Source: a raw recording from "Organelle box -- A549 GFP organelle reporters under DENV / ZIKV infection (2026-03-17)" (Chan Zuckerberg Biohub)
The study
Live A549 human lung adenocarcinoma cells, each well carrying one GFP-tagged organelle marker, were imaged in 3D every 6 h on a spinning-disk confocal in two uninfected control wells, a Dengue-virus well and a Zika-virus well.

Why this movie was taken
It is one of many fields in a collection made to compare organelle reporters with and without infection; nobody chose it for what it shows, and it may be uneventful. This is a field of well D1, to which Zika virus was added. Left: GFP-tagged NPM1, a nucleolus marker, as the archive's maximum projection, which may not span the cells' whole depth (gamma 0.7; the brightest parts can saturate). Right: label-free phase, one plane, same field. Five frames, at 0, 6, 12, 18 and 24 h after the first; 0.353 µm per pixel. Filming began a few hours after virus was added; exact delay and dose are not given. No channel reports which cells are infected. Cells can move, divide or detach unseen between frames. Bleaching, drift and focus are not corrected. Fields of one well may overlap and are not independent replicates.

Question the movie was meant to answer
Do the NPM1-GFP signal, the nuclei and the cells' appearance in phase change over 24 h in the Zika-virus well, and does any change differ from the uninfected and Dengue-virus wells?

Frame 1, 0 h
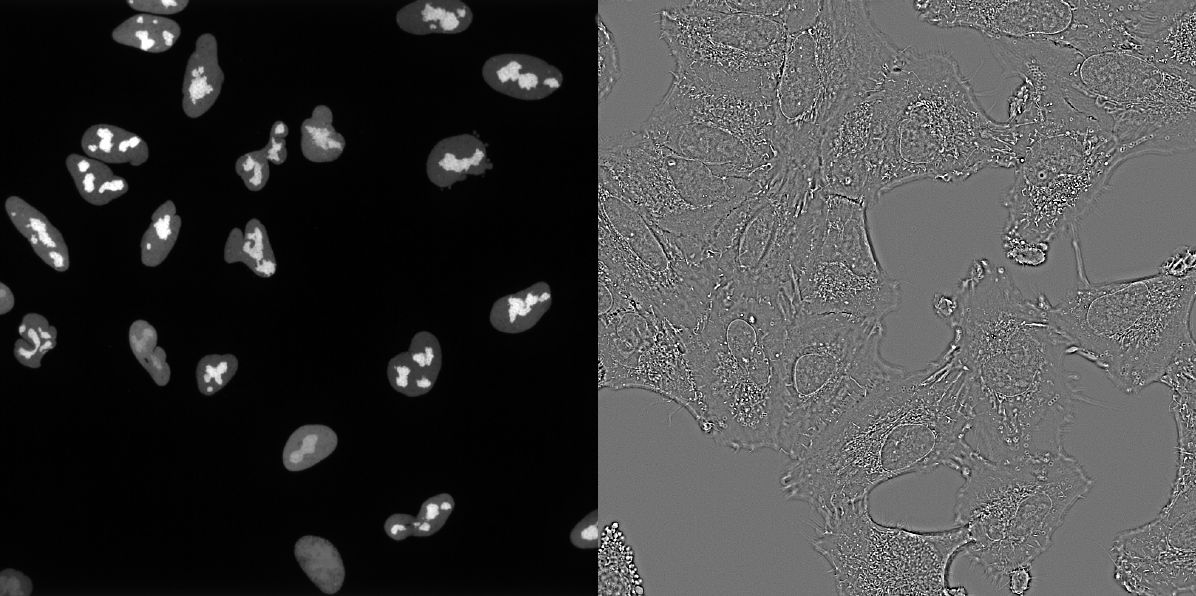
These A549 lung carcinoma cells build ribosomes in their nucleoli, where rRNA is transcribed, processed and joined to ribosomal proteins. NPM1 is concentrated in the outer granular component, a liquid-like condensate held together by its binding to rRNA and proteins, and exchanges with a nucleoplasmic pool. In other work, blocking rRNA synthesis or stressing the nucleolus rounds up nucleoli or releases NPM1, so its distribution reports nucleolar state. Zika virus copies its RNA at ER membranes in the cytoplasm, but flavivirus capsid protein can also enter nuclei and nucleoli, so infection could act on them directly or through general stress.

A few hours after virus addition, most cells hold NPM1 in several irregular, knobby nucleoli above a dim nucleoplasm, as expected of active ribosome production. A few nuclei differ: NPM1 is more diffuse in them, with faint nucleoli or almost none, perhaps from stress, cell-cycle stage or differing reporter expression. Several nuclei are lobed or dumbbell-shaped, and one has a ragged edge with small outlying specks, possibly envelope damage or early mitosis. Such irregularity is common in cancer lines and cannot be credited to virus this early. Phase shows mostly flat, spread, attached cells with granular cytoplasm, so there is no widespread cell death yet.

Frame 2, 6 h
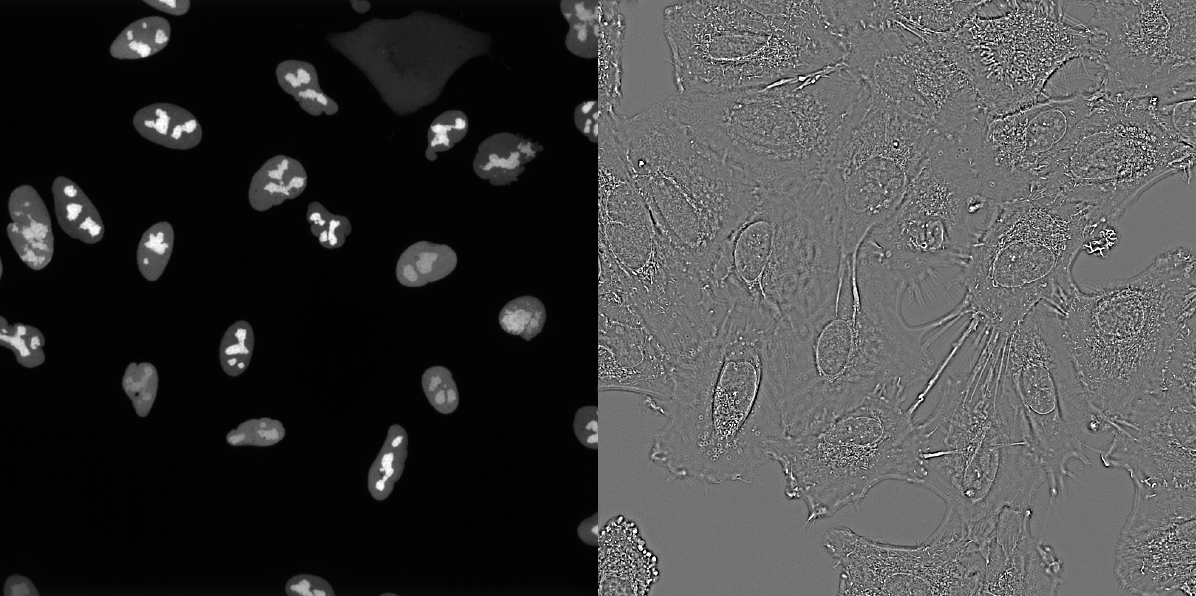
Most cells are still running active ribosome factories: NPM1 stays concentrated in knobby nucleoli, and one nucleus that barely moved keeps its large nucleolus and small companion. NPM1 in these condensates exchanges within minutes, so the lasting shape probably reflects continuing rRNA synthesis and the underlying chromatin scaffold.

One cell is most likely in mitosis. Its nucleus and nucleoli have dissolved and NPM1 fills the whole body evenly, leaving a dark, irregular band near the middle, as condensed chromosomes would. Its summed NPM1 signal is close to that of a typical nucleus here, so the protein has been redistributed rather than lost. The cell stays flat and angular, but A549 cells in this experiment's uninfected wells take the same flat form, with the same dark band. Two other nuclei hold patchy, mottled nucleoli, perhaps disassembling before division or stressed.

What appears to be the ragged, speckled nucleus from 0 h is still ragged, making lasting envelope damage likelier than early mitosis. Cells have moved and reshaped, some stretching into long straight processes, but remain attached without widespread death. Nothing yet points specifically to Zika virus.

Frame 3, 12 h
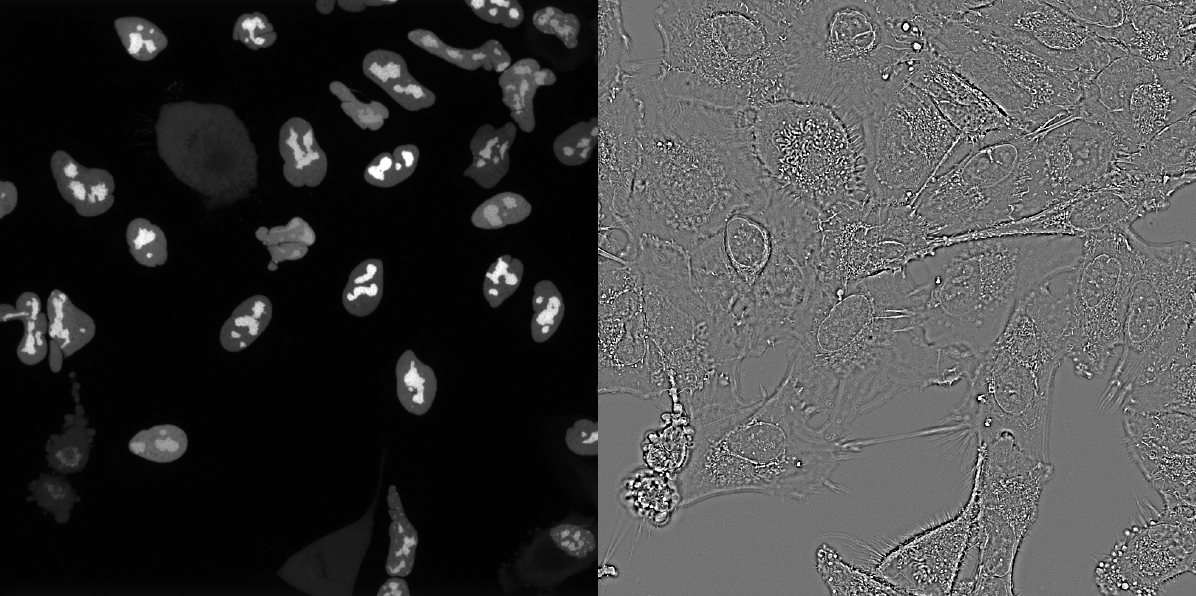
Most cells keep making ribosomes: NPM1 remains dense in knobby nucleoli, so there is no field-wide nucleolar collapse. Several cells are dividing or have just divided. Two spread cells hold NPM1 evenly through their bodies around a dark, irregular bar, as chromosomes in mitosis would leave, and short retraction fibres fringe their edges. Another has a nucleus packed with many small NPM1 bodies above a hazy cytoplasm, as when daughters rebuild nucleoli and re-import NPM1. Its beaded margin, like that of a spread cell at the field's edge at 0 and 6 h, need not mean death.

Two neighbouring cells are rounded and strongly blebbed in phase. Each carries dim NPM1 in its cytoplasm and a central clump, a ring in one. A matched pair like this fits daughters leaving mitosis, when cells also bleb, though death during or after division is not excluded.

More nuclei look folded or budded, one split by a deep cleft, with weaker nucleoli in some. In other work Zika condenses the ER into a compartment beside the nucleus and dents it (PMC8699624), but misshapen rebuilding after mitosis, crowding or A549 instability could do this too. Cells have moved too far to trace most individuals, so infection remains unproven.

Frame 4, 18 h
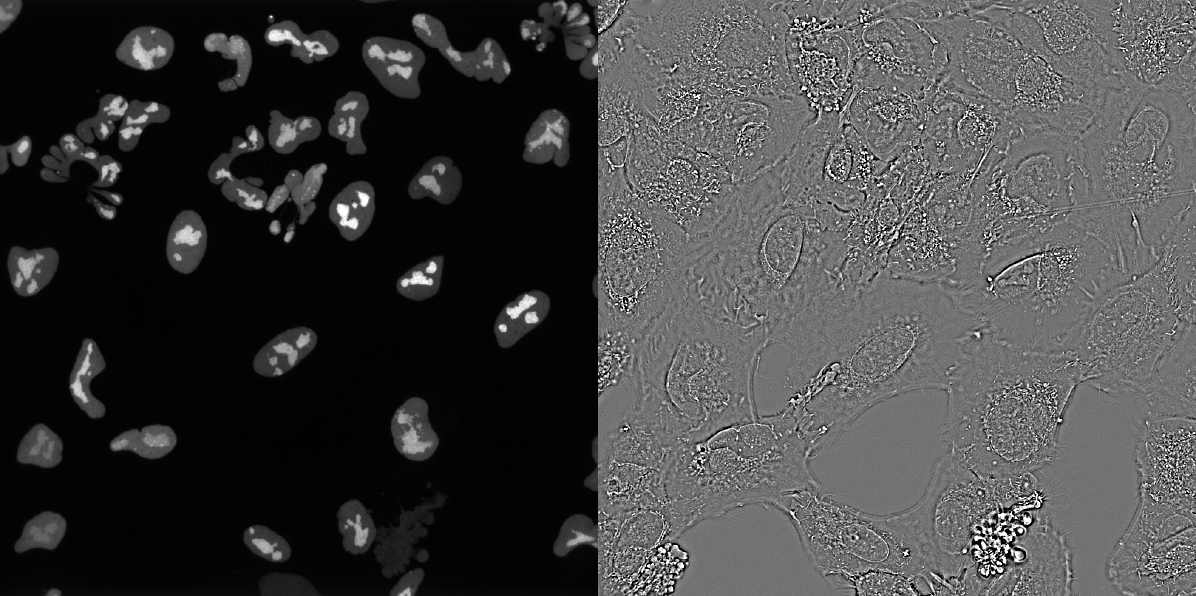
Nuclear shape is now failing in several cells while their nucleoli largely persist. In at least four places nuclei have become clusters of finger-like lobes or separate pieces, some fanned in an arc around a point in the cytoplasm, with thin NPM1-containing threads joining fragments. Many lobes still hold NPM1-dense nucleoli, so chromatin and ribosome assembly probably continue; in others NPM1 is more diffuse. These cells remain spread, with dense granules in phase where the lobes gather, unlike the shrunken fragments of apoptosis.

Two routes fit. In other work Zika condenses the ER into a ring-like compartment organised by the centrosome and microtubules, and the nucleus bends around it (PMC8699624), so fans could form by pulling or pressing on the envelope. Alternatively, chromosomes left around a shared pole by a failed mitosis could each rebuild a lobe; a cell in mitosis lay within about 50 µm of two of these clusters at 12 h, but nothing links them across the gap.

Another cell has broken into blebs with dim NPM1 and no nucleus, as in apoptosis. A flat cell cut by the field's edge is evenly filled with NPM1 and is probably dividing. Smooth oval nuclei with bright, knobby nucleoli persist nearby, so the response is uneven.

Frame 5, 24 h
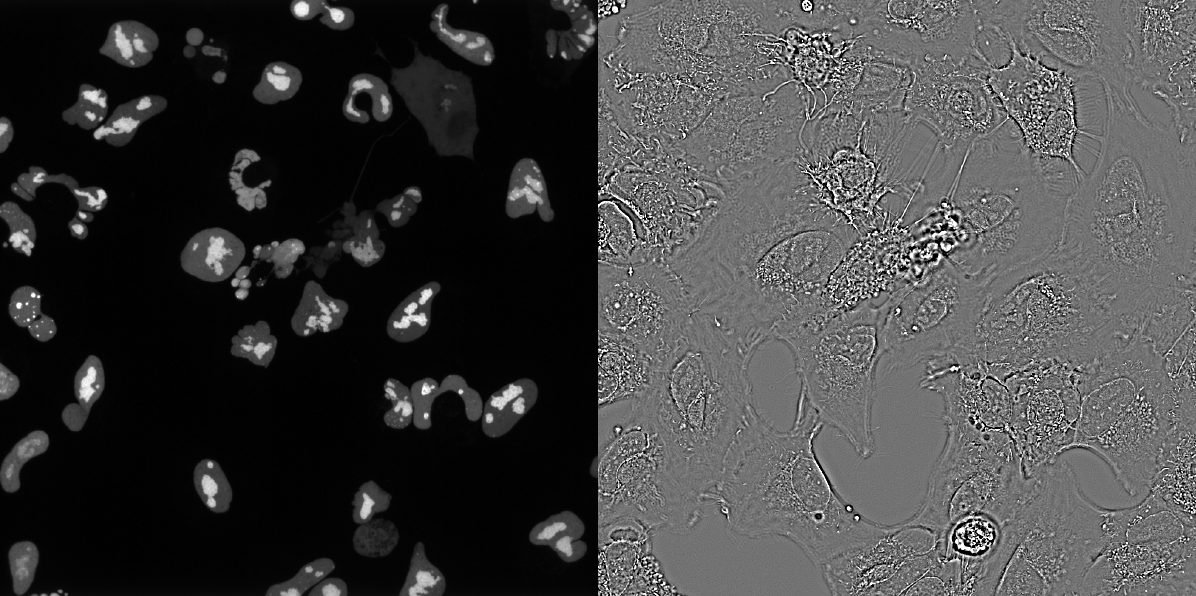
Some damaged cells are now contracting, while others live on with misshapen nuclei. Two have drawn in their bodies, leaving spiky retraction fibres in phase; one holds a C-shaped, crumpled nucleus with NPM1 spread through it, the other a few dim rounded fragments. Nearby, a lobed nucleus has probably broken into small spheres beside a blebbing, probably dying cell.

An arc and a rosette of nuclear lobes sit about where similar clusters lay at 18 h and still hold nucleoli. They are probably the same cells, so multilobed nuclei can apparently persist for 6 h without collapsing. More nuclei curve around a cleared centre. In some, nucleoli stay knobby inside the bent nucleus, so deformation need not stop ribosome assembly; in a few, NPM1 sits in small round dots, as when rRNA synthesis falls.

Another angular cell with retraction fibres has NPM1 evenly through its body and no nuclear outline around it, apart from two small bright bodies and an oval region that excludes it. Mitosis with nucleolar remnants fits best, since uninfected cells here look alike, but a leaky envelope is possible. One smooth, round cell with dim, mottled NPM1 could be mitotic or dying.

Many neighbours still look healthy. The curved nuclei fit Zika's perinuclear remodelling, but no channel shows which cells are infected.

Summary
A549 cells assemble ribosomes in nucleoli, where NPM1 condenses with rRNA and exchanges with a nucleoplasmic pool; its distribution reports nucleolar activity, envelope integrity and also mitosis, when nucleoli dissolve. At 0 h most nuclei were oval with bright, knobby nucleoli, though a few were lobed, dumbbell-shaped or ragged. At 6 h one flat cell, and at 12 h two more, had NPM1 throughout around dark chromosome-like bars, so cells were dividing. At 12 h a blebbed pair, dying or finishing division, had appeared and more nuclei were folded or budded. At 18 h several nuclei had become fans or clusters of lobes, many still holding nucleoli, and one cell had fragmented. At 24 h multilobed nuclei persisted beside C-shaped nuclei, fragments, contracted cells with retraction fibres and healthy-looking neighbours. Nuclear form thus failed more widely than nucleolar organisation, through force on the envelope, faulty mitosis or both. The field still filled with attached cells, so death stayed limited.

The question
Partly answered. Nuclear shape changes most, and more than in the controls examined. In two Zika, two Dengue and two uninfected fields, clearly concave nuclei were 3 of 28, 2 of 34 and 3 of 24 at 0 h, and 39 of 103, 28 of 110 and 9 of 96 at 18 and 24 h pooled. Small separate NPM1-bearing pieces at 18 and 24 h numbered 47, 10 and 6. The numbers depend on threshold and include touching neighbours, but a moderately stricter cut kept the order. Dengue fields lie between, so the change is not unique to Zika. NPM1 stays nucleolar in most cells; its spread through flat cells looks like mitosis and also occurs uninfected. Blebbing and rounding in phase occur uninfected too, so they do not separate the wells. With one well per virus and infected cells unmarked, Zika causation is plausible, not shown.

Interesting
1. Nuclear lobes fan around a shared point or cleared centre (18, 24 h). Zika and Dengue viruses both condense the ER into a compartment beside the nucleus, which becomes concave in Zika-infected cells (PMC8699624), and Zika disturbs mitosis in other cells (PMC5303270, PMC5180086), so pressing, pulling and failed mitosis all fit. The geometry is clear, the cause uncertain. Stain for Zika envelope protein, centrosome, tubulin and lamin, and test nocodazole or dynein inhibition; filming every few minutes would show whether the lobes follow mitosis.

2. Flat cells fill with NPM1 (6, 12, 18, 24 h). In the clearest two the total signal matches a typical nucleus and a dark bar remains, so I favour flat mitosis strongly; the 24 h cell with two bright bodies is less certain. Co-image DNA and an NLS reporter and stain for phospho-histone H3.

3. Nucleoli often stay knobby inside bent nuclei, while a few nuclei carry small round NPM1 dots (24 h). Ribosome synthesis may survive deformation and fail separately. I am fairly sure of the contrast, not its meaning. Measure nascent rRNA by 5-ethynyluridine labelling alongside viral antigen and capsid.

